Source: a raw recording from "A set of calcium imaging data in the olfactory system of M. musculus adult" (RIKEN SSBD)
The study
In vivo two-photon GCaMP imaging at several stages of the adult mouse olfactory system, comparing activity during nasal airflow (natural breathing, artificial sniffing or continuous flow) and during odors at several dilutions.

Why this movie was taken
It is one trial of a guaiacol/acetophenone series under periodic or continuous airflow. Here the label indicates guaiacol 1:1000 with continuous airflow in place of sniff pulses; the odor itself may be pulsed. The tissue is olfactory bulb, mitral/tufted cells (dendrites in glomeruli, inferred). GCaMP (variant not recorded) brightens when calcium rises. Both stacked panels show the same 509 x 24 µm strip, 0.66 µm per pixel. Top: gray fluorescence. Bottom: dF/F against the mean of 47-52 s, blurred 4 µm; black no change, red +30%, yellow +80%, white +150% or more, blue -25%, cyan -50%. 207 frames, 0.106 s apart, each the mean of 3 scans, cover 47.0-68.8 s of a 76 s recording. Odor timing is not recorded; onset near 54 s is inferred from sampled trials of the series. There is no motion or bleaching correction and detector offset is not subtracted, so movement or drift can mimic signal.

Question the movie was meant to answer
Does mitral/tufted calcium change around the odor period under continuous airflow, and if so where, when and in which direction?

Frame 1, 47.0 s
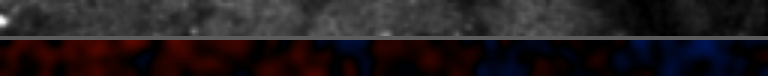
Mitral and tufted cells, the output neurons of the olfactory bulb, are near rest here, several seconds before the inferred odor onset. Each usually sends one apical dendrite into a single glomerulus, where axons of sensory neurons sharing one odorant receptor excite it with glutamate, while periglomerular and short-axon cells restrain both the axon terminals and the dendrites. Depolarization and spikes admit calcium, which GCaMP reports with a lag of a few tenths of a second. Sensory neurons can also respond to the mechanical force of air, so airflow itself can drive or adapt this circuit; continuous flow removes the sniff rhythm and tests how guaiacol is encoded without it.

The GCaMP-filled neuropil forms broad, mottled patches a few tens of micrometers or more across with darker gaps between, consistent with dendritic tufts in neighboring glomeruli, though their borders are uncertain. The compact bright spot at one end could be a soma or a thick dendrite cut in cross-section. Calcium is slightly above the 47-52 s mean across much of the half nearest that spot and slightly below it in the dim far end, where a small denominator exaggerates noise. These weak deviations probably reflect ongoing activity, noise or slow drift; one frame cannot separate them.

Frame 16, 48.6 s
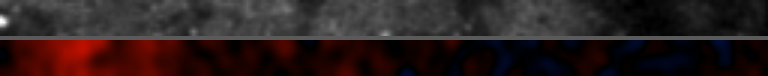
Before the inferred odor onset, mitral and tufted dendrites are already active, and the activity is organized by patch. The patch about 60 µm wide, second from the bright spot, swings from about 10% above its mean at 47.5 s to about 10% below at 47.9 s and back to about 10% above at 48.2 s. The fourth patch also rises by nearly 10%, at 47.5 and again near 48.0 s. By 48.6 s the second has quieted, and calcium has instead risen in the patch next to the spot, by about 12% on average and roughly 20% at its peak; that patch was slightly below its mean 0.2-0.3 s earlier.

Such alternation, with a fairly sharp border between the two, fits separate glomeruli whose tufts share sensory input and dendritic coupling within each glomerulus but not across the gap. The drive could be spontaneous bursts, or sensory axons excited by airflow; nothing here separates these. The small bright landmarks hold position, arguing against sideways movement, though a small shift in depth remains possible. The speed of these reversals makes slow drift, suggested earlier, an unlikely main cause. Whether the latest rise lasts is still open.

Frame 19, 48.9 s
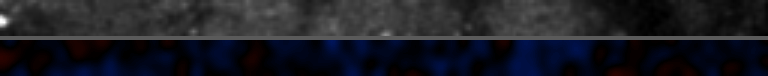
The calcium rise beside the bright spot was brief: the mitral and tufted dendrites there return to baseline within about 0.3 s, settling the question left open. From a patch average near 12% (about 20% at its brightest), the signal eases to 10% at 48.7 s, halves to about 5% at 48.8 s and is at or slightly below the mean at 48.9 s. The decline involves the whole active patch, about 125 µm long, and keeps its border with the second patch, which supports a shared glomerular drive, though two co-active glomeruli could also fill that length.

Excitation has probably stopped, perhaps cut short by periglomerular inhibition, while membrane pumps and exchangers clear calcium. So quick a fall suggests a short burst reported by a fairly fast GCaMP.

The other patches end a few percent below the mean, which is too weak and shared to separate inhibition from a slight shift in depth. Any odor response must stand out from such brief, patch-wide events.

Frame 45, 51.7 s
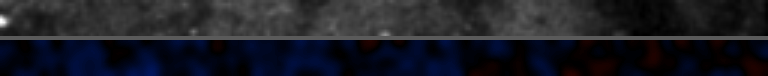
Mitral and tufted dendrites go through another spell of weak patch-wise activity, then settle to a quieter level by about 51 s, still before the inferred odor onset. At 49.3 s calcium is up by only about 6% in the second and third patches and less in the first, while the fourth is about 8% below its mean, having been 7% above it 0.2 s before. By 49.9 s the second has fallen slightly below its mean and the fourth and third are about 5% up. Opposite changes in neighboring patches argue against a uniform depth shift or a change in illumination, and fit separate glomeruli bursting at different times, perhaps with interglomerular inhibition.

A last rise of 6-7% in the second and third patches comes at 50.5 s, just after a shared dip. From about 51 to 51.7 s no comparable patch-wide rise follows. Most patches sit a few percent below the mean, probably because the reference window averages in the bursts. That also offers a simpler reading of the shared dip at 48.9 s: rest, rather than suppression.

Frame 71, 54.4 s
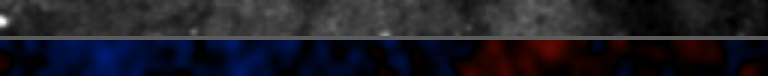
The mitral and tufted dendrites resume patch-by-patch activity across the inferred odor onset, with no response yet that clearly stands out from it. After the quiet spell, calcium in the first patch goes from about 7% below its mean at 51.9 s to 6% above at 52.2 s. The second patch then rises by about 4% near 53.0 s and 4-7% at 53.3-53.5 s, while the first and fourth sit below their means. By 54.0 s the second and fourth patches are 6-8% below. At 54.3-54.4 s the fourth is 5-7% above its mean, up to about 10% in places, while the first and second are about 5% low.

The fourth patch's dip and rebound could be early inhibition followed by odor-driven excitation, since periglomerular and short-axon cells can suppress tufts quickly. A chance pause and burst explains it equally well: the swing is no larger than those seen before. Opposite signs in different patches again argue against a uniform depth shift. Persistence beyond about half a second would favor odor drive.

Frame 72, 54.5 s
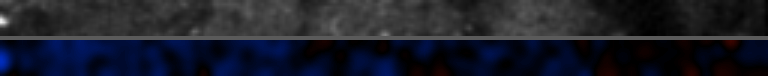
The fourth patch's mitral and tufted dendrites do not sustain their rise, so this swing gives no support for an odor response. From about 5% above the mean at 54.4 s, their signal falls to about 3% below within a single 0.1 s step, while the first and second patches stay about 5% low. A change of 8 points is within about twice the usual step-to-step scatter of this patch, so a short burst ending, a pause in drive or noise could each produce it.

The bright soma or thick dendrite dims more sharply, by about 15% on average and nearly 20% at its darkest, and shrinks at its edge, the largest such dip so far. The patches and landmarks hold their positions within a small fraction of a micrometer, so no sideways jump of the tissue accompanies it. A momentary change in depth or noise at this cut edge of the field is possible, but it does not account for the patch activity. Inhibition could lower resting calcium, but a single weak step cannot show it.

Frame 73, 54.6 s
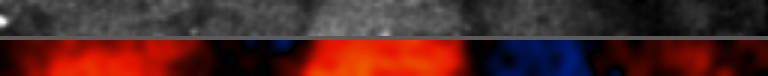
Mitral and tufted dendrites in two patches now fire strongly together, the first event that clearly exceeds the pre-odor bursts and the best candidate so far for a guaiacol response. Within one 0.1 s step, calcium rises to about 35% across the third patch, about 105 µm long, and to about 20% in the first, where it is uneven and reaches about 35% in places; earlier bursts averaged at most about 12% over a patch. The second patch between them stays near baseline, so excitation seems confined to particular glomeruli, probably those whose sensory axons carry guaiacol-sensitive receptors.

The abrupt, patch-wide rise fits a synchronized burst driven by sensory glutamate and shared dendritic coupling; the third patch's larger start suggests slightly earlier or stronger input. Its size and sharp borders, with landmarks in place, make motion an unlikely cause. The fourth patch is about 7% low, more evenly than before; lateral inhibition is possible but unproven. The far end rises by about 13%, where dim signal exaggerates change. Persistence will test odor drive against a large spontaneous burst.

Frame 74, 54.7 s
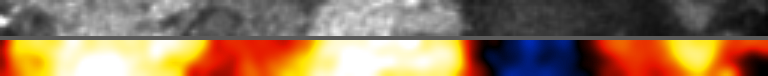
Mitral and tufted dendrites are now in a strong, widespread excitation, very probably the guaiacol response. Calcium signal in the first and third patches climbs from roughly 20-35% to about 100-150% or more above the mean within 0.1 s, and their tufts brighten plainly in the raw fluorescence. Such steep growth fits a continuing barrage of sensory glutamate amplified by dendritic coupling within each glomerulus, and movement cannot readily explain it.

The second patch, near baseline one step ago, joins at about 40%, more on the side facing the third patch. Its glomerulus may receive weaker or later input, though out-of-focus light from its bright neighbors could contribute. The far end also rises, to about 85% in a spot some 30 µm wide that brightens in the raw image, so its weak rise at 54.6 s was probably the start of a real response.

The fourth patch stays about 10% low between active neighbors. This excludes a general brightening and makes lateral inhibition more plausible, but lost spontaneous drive would look similar.

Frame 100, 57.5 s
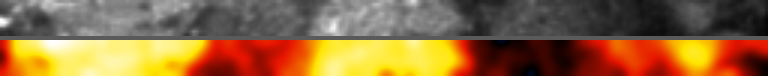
The mitral and tufted dendrites sustain a guaiacol response for almost 3 s, delivered as a regular train of calcium pulses about 0.6 s apart. In the first and third patches calcium peaks near 140-175% about every 0.6 s, at 54.9, 55.5, 56.1, 56.7 and 57.3 s, and falls to about 55-75% between peaks, never reaching baseline. The second and far-end patches pulse with them, and the third turns upward slightly ahead of the first. The period equals the artificial sniff interval used in this series, yet no such strong pulsing preceded the response, so odor arriving in pulses within steady air is the likeliest cause. Natural breathing or a network rhythm started by odor is less likely but not excluded.

The second patch's peaks shrink from about 85% to 45% while the third's hold near 160%, so its glomerulus adapts or is inhibited separately; stray light from its neighbors should not fade this way.

The fourth runs in antiphase, 7-17% below its mean at the others' peaks and about 10% above it in their troughs. Pulsed lateral inhibition fits, but delayed excitation of its own would give the same timing.

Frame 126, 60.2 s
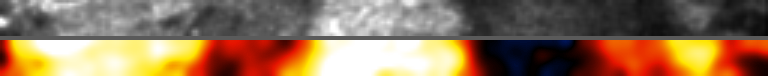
The mitral and tufted dendrites keep following guaiacol pulses almost 6 s after the response began, and adaptation differs between glomeruli. The 0.6 s train continues without a missed beat, with peaks near 57.9, 58.5, 59.2, 59.7 and 60.3 s. The third patch still peaks at about 145-155%, little less than at the start, and falls to 50-70% between pulses. The first has slipped from about 175% at its first peak to about 140%, and the far end from about 120% to 95%. The second has lost most of its response, from about 85% to 35-40%, with troughs below 10%. Receptor adaptation, depletion of sensory transmitter or growing periglomerular inhibition could each weaken them; the differences suggest glomerulus-specific input or inhibition.

The fourth patch stays in antiphase, but its balance shifts: its dips shrink to 3-8% while its rises grow to about 13-24%. Fading inhibition or strengthening delayed excitation would both do this. The swing is largest in the middle of the patch and its landmarks hold position within about 0.1 µm, which argues against sideways movement; depth movement is not excluded.

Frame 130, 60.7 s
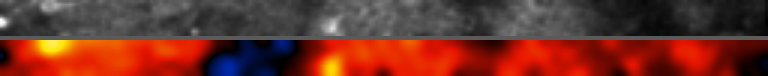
The mitral and tufted dendrites lose most of their excitation together, in the deepest trough since the response began; whether guaiacol has ended or only paused is open. After a tenth peak at 60.3-60.4 s, calcium in the first and third patches falls smoothly from about 140% to about 35-40% by 60.7 s, as drive drops and pumps and exchangers clear calcium. A trough is due at this point in the 0.6 s train, so only the next 0.1-0.2 s will tell. Compact bright spots in both patches stay higher, near 90% and 60%, perhaps thick dendrites or somata, whose larger volume clears calcium more slowly.

The fourth patch, about 8% low at 60.4 s, turns upward in the same step that its neighbors start to fall and reaches about 27%. It arrives on time for its usual antiphase rise, only somewhat larger than the others. Its raw signal brightens while landmarks hold position, so inhibition lifting or its own delayed input is likelier than sideways movement. The second patch drops slightly below its mean, by about 10% in places, suggesting lingering inhibition or lost baseline drive.

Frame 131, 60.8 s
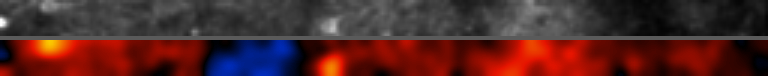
The mitral and tufted dendrites in the responding glomeruli keep losing excitation, consistent with calcium clearance continuing without renewed drive. Calcium in the first and third patches roughly halves within 0.1 s, to about 20% above the mean, well below every earlier trough. In each earlier cycle it had turned upward again by about 0.4 s after the peak, so the pulse now due has not come, and guaiacol delivery has probably ended. The compact spots fall more slowly in proportion, from about 90% and 60% to 65% and 40%, which supports slower clearance in thicker processes.

The second patch sinks to about 11% below its mean, across most of its width. This exceeds the few-percent quiet level seen before odor, so active inhibition after the response, perhaps periglomerular, becomes more plausible than lost spontaneous drive alone; a depth shift could still contribute.

The fourth patch levels off near 28%, up to about 35% in places, and is now the most active. A peak here, about 0.4 s after the others' last one, fits its usual antiphase timing, by release from inhibition or delayed input.

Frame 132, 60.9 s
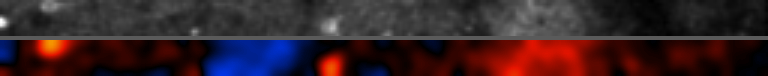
The first and third glomerular patches have nearly finished shedding their calcium, so their mitral and tufted dendrites are probably receiving little excitatory drive. Their signal falls from about 20% to roughly 5-10%, with small areas already at or below the mean. Because the reference includes pre-odor bursts, true rest probably lies slightly lower, so this still fits roughly exponential clearance by pumps and exchangers. The compact spots keep about 50% and 30%, again lagging the surrounding fine tufts.

The fourth patch begins to decline, from about 28% to 23%, with its raw signal still bright. Its peak has therefore passed at about its usual time after the others' last one. Release from inhibition alone should restore only its own baseline, so the excess suggests rebound or its own delayed input.

The second patch stays about 14% low, hardly deeper than before, so any suppression has probably reached a plateau. The other responders should now be near the top of another pulse had guaiacol continued; their near-baseline calcium strengthens the case that it has ended.

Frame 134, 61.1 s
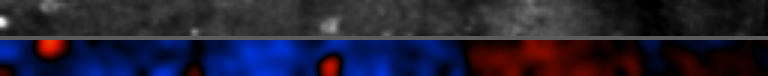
The mitral and tufted dendrites of the first and third patches go past baseline, from about 5-10% above the mean at 60.9 s to about 5-8% below it by 61.1 s. This slightly exceeds the few-percent quiet level seen before odor, so calcium clearance alone may not explain it. Periglomerular inhibition, after-hyperpolarization or lost airflow-driven activity could each lower calcium; a small depth shift could add to it. The second patch stays lowest, near 15% down, but is less distinct now that its neighbors follow. The compact spots remain about 30% and 15% up and still falling, the same slow clearance.

The fourth patch falls from about 23% to 10%, so its large excess was transient. Simple release from inhibition should not produce such a peak, which favors a brief rebound burst or delayed input that is now fading.

No renewed drive appears. In the 0.6 s train another peak was due at about 60.9-61.0 s, and its absence shows that the pulsed excitation has stopped; guaiacol delivery has very probably ended.

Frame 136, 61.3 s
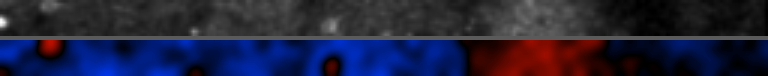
The mitral and tufted dendrites of the first three patches settle into a shared undershoot instead of recovering. The first and third sink to about 9-12% below the mean, while the second eases from 15% to about 11% low, so its deeper suppression may be lifting. One common cause now seems likelier, such as broad periglomerular inhibition, lost background drive or a slight depth shift. The compact spots keep declining, to about 20% in the first patch and near baseline in the third, so even the slower processes have nearly cleared their calcium. The far end slips about 5% below its mean.

The fourth patch stops falling and holds about 13% above its mean at 61.2 and 61.3 s, strongest in its middle. Beneath its transient peak its tufts therefore keep a modest elevation, probably from continuing input of their own or disinhibition while their neighbors are quiet. No guaiacol-like pulse returns to the responders.

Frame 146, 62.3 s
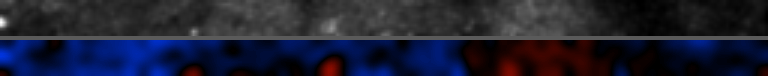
The responding mitral and tufted dendrites pass two more times when a 0.6 s train would have peaked, about 61.6 and 62.2 s, without renewed excitation, so guaiacol drive has ended. The first patch, and the third for most of this second, stay roughly 10-14% below the mean. An undershoot lasting over a second fits continuing inhibition, prolonged after-hyperpolarization or lost background drive, with a small depth shift still possible.

The second patch sinks to 16% below its mean at 61.5 s, returns to near its mean by 61.8 s, then hovers about 2-8% below it. Recovering before its neighbors, it shows that no single shared cause explains all three undershoots. A small spontaneous burst may have helped lift it.

The fourth patch declines unevenly from about 13% to 6%, as its separate drive or disinhibition wanes. The first patch's compact process has cleared its calcium. The third patch and its compact spot move up together near 62.3 s, the patch to about 6% below its mean and the spot to nearly 10% above, which could begin recovery.

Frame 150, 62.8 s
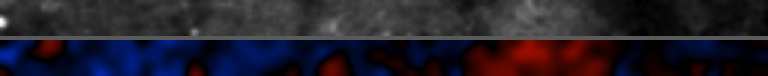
The fourth patch's mitral and tufted dendrites stay modestly active while the former responders stay quiet. Its calcium flickers from about 10% at 62.5 s to near baseline at 62.6 s, then recovers over two steps to roughly 12%, averaged over its width. Irregular bursts from its own input, perhaps released by its neighbors' silence, would fit, but the isolated one-step dip is only about twice the patch's usual scatter and could be a pause, noise or slight movement.

The first and third patches drift upward, to about 5% below the mean in the first and near the mean in the third. Their undershoot is probably lifting slowly as inhibition or after-hyperpolarization fades. The second stays about 5-7% low, close to pre-odor quiet. The third patch's compact spot stays a few percent up, so its earlier rise was not just momentary. No guaiacol-like excitation returns, in keeping with the odor's end.

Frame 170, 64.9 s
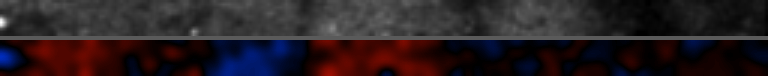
The mitral and tufted dendrites return to weak, patch-wise activity like that before odor, and the undershoot lifts at different times in different glomeruli. The third patch recovers first of the two strong responders, reaching 7-9% above its mean by 63.1-63.2 s and staying modestly up. The first remains about 5% low until roughly 63.8 s, first rises above baseline at 64.1 s, and reaches about 6% above by 64.9 s. Inhibition or after-hyperpolarization has probably faded separately in each, with ongoing or airflow-driven input returning; a single depth shift would not give this order.

The second patch rises to about 4% above its mean at 63.2 s but is again about 7% low by 64.9 s, between two elevated neighbors. Lateral inhibition or lost drive could explain this.

The fourth patch eases from about 12%, briefly regains about 10% at 64.2 and 64.7 s, then settles near baseline. Its excess broadly fades as its neighbors recover, which fits disinhibition, but it and the third are up together at 64.2 s, so the opposition is loose. No guaiacol-sized excitation returns.

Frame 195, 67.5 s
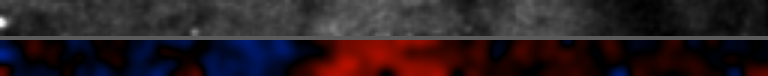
The mitral and tufted dendrites stay in weak, separately timed activity, with the third patch now the exception: its calcium never returns to the mean. It holds about 4-12% up throughout, then averages 14% across its width at 67.5-67.6 s, up to 20% in places, while the second patch next to it is about 6% low. That latest rise matches the largest pre-odor bursts and is far below the guaiacol response, so a spontaneous or airflow-driven burst is the simplest reading. The sustained elevation beneath it could be raised background drive in a strongly driven glomerulus.

The first patch's recovery is not a steady climb: it falls slightly below the mean at 65.2 s, reaches about 7% at 66.8 s and drops again. The second mostly stays low, with a brief rise to about 6% at 66.5 s, when the fourth dips by a similar amount. The fourth then makes the sharpest single rise, to about 13% at 66.9 s, and falls within 0.2 s. These fluctuations fit intermittent bursts.

The bright soma or thick dendrite remains below its mean at nearly every moment, so a lasting small depth shift or bleaching may bias these weak offsets.

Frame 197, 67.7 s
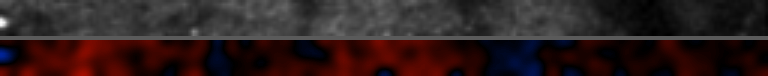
The mitral and tufted dendrites show only small, separate changes in each glomerular patch, with no return of guaiacol-sized excitation. In the first patch, calcium climbs over two steps from about its mean to 8% above it, across most of its width. This fits a short spontaneous or airflow-driven burst like those before the odor.

The third patch's latest burst is already over: its average drops from 14% to 7-8% within 0.1 s, then levels off, leaving the modest elevation that has persisted since 63.1 s. Such a rapid fall may include noise or slight movement as well as calcium clearance. The second patch comes back from about 6% low to near its mean, so its dip was transient. The part of the fourth nearest the third slips slightly below its mean, while the rest stays near baseline. Local inhibition, lost drive or a small depth shift could explain that partial dip.

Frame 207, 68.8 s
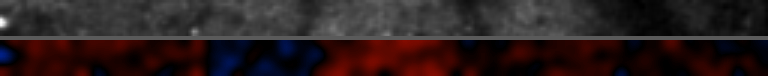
The mitral and tufted dendrites end the movie in weak activity, with no second guaiacol response. The third patch stays about 7-12% above its mean throughout, extending its elevation since 63.1 s. The same patch ends raised in the other guaiacol trial but not in an acetophenone trial under the same airflow, so lingering background drive after guaiacol is plausible. A small lasting depth shift remains possible, since the bright soma or thick dendrite is still mostly below its mean.

The first patch's rise peaks near 11% at 67.9 s, falls to about its mean by 68.2 s, then fluctuates between baseline and about 7%. The second goes from about 6% up to 5% low. Changes this small and fast are hard to tell from noise or movement.

Overall, this trial supports strong excitation from about 54.6 to 60.5 s in the first and third patches and the far-end spot, weaker in the second, delivered as ten pulses 0.6 s apart, with antiphase swings in the fourth. Calling these guaiacol-driven excitation and lateral inhibition remains an inference without recorded odor timing.

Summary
Mitral and tufted cells collect sensory-axon input through dendritic tufts in glomeruli, where local interneurons restrain them; GCaMP reports the resulting calcium. From 47 to 54.5 s, the glomerular patches show weak, separately timed fluctuations, at most about 12% averaged over a patch. At 54.6 s the first and third patches from the bright soma or thick dendrite rise together by 20-35%, exceeding 100% by 54.7 s. The second joins more weakly, and a spot at the dim far end also rises. The excitation lasts about 6 s as ten calcium pulses 0.6 s apart, peaking near 140-175% in the first and third patches and falling to about 50-75% between. The second patch's peaks shrink from about 85% to 30%, while the third's barely decline. The fourth patch pulses in antiphase, dipping 3-17% at the others' peaks. After the tenth peak at 60.3-60.4 s, the responders lose their calcium within about 0.6 s; the first three patches then dip 10-15% below the mean while the fourth stays active. The undershoot lifts patch by patch from about 62 to 65 s, and weak activity resumes.

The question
Yes for calcium change, with timing relative to odor inferred. The first and third patches and the far-end spot rise strongly, and the second moderately, from 54.6 to about 60.5 s. The frames at 54.6, 54.7, 56.1 and 60.2 s show this, against 47.0 and 54.5 s before it. Decreases are weaker: the fourth patch drops up to about 17% during the early peaks, and the first three undershoot afterward (61.1-62.3 s). A second guaiacol trial and an acetophenone trial under the same airflow repeat the onset within about 0.3 s, the 0.6 s pulsing, the fourth patch's antiphase and the undershoot, so chance bursts and movement are unlikely causes. Odor is very probably the drive; without recorded odor timing or a blank trial this stays an inference, and this trial alone cannot isolate the effect of continuous airflow.

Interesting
1. The fourth patch opposes its neighbors in every cycle, and its last rise, to about 28% at 60.8 s, comes at its usual delay after their final peak. This could be pulsed lateral inhibition with rebound, or its own delayed input. In other work, suppression locked to inhalation appears in a small minority of mitral and tufted responses (PMC6597857). I am confident of the opposition and unsure of the cause. Glutamate imaging of its sensory input, or silencing of short-axon cells, would test it.

2. The responders pulse every 0.6 s despite the continuous-airflow label. That is the series' artificial sniff interval, and strong pulsing at this period is absent before the response here but runs throughout a periodic-airflow trial. Guaiacol is therefore probably delivered in pulses within steady air. I am highly confident of the rhythm and fairly confident of the cause. Odor-valve and respiration records would settle it.

3. Glomeruli adapt and recover separately. The second loses more than half its response during odor and the third little; afterward the second nears its mean by 61.8 s, the third rises above it by 63.1 s, and the first recovers after about 63.8 s. The second guaiacol trial shows a similar order. Inhibition, after-hyperpolarization or sensory input may differ among them. I am fairly confident of the order, less of the mechanism. Motion-corrected repeats, then local block of GABA receptors, would test it.

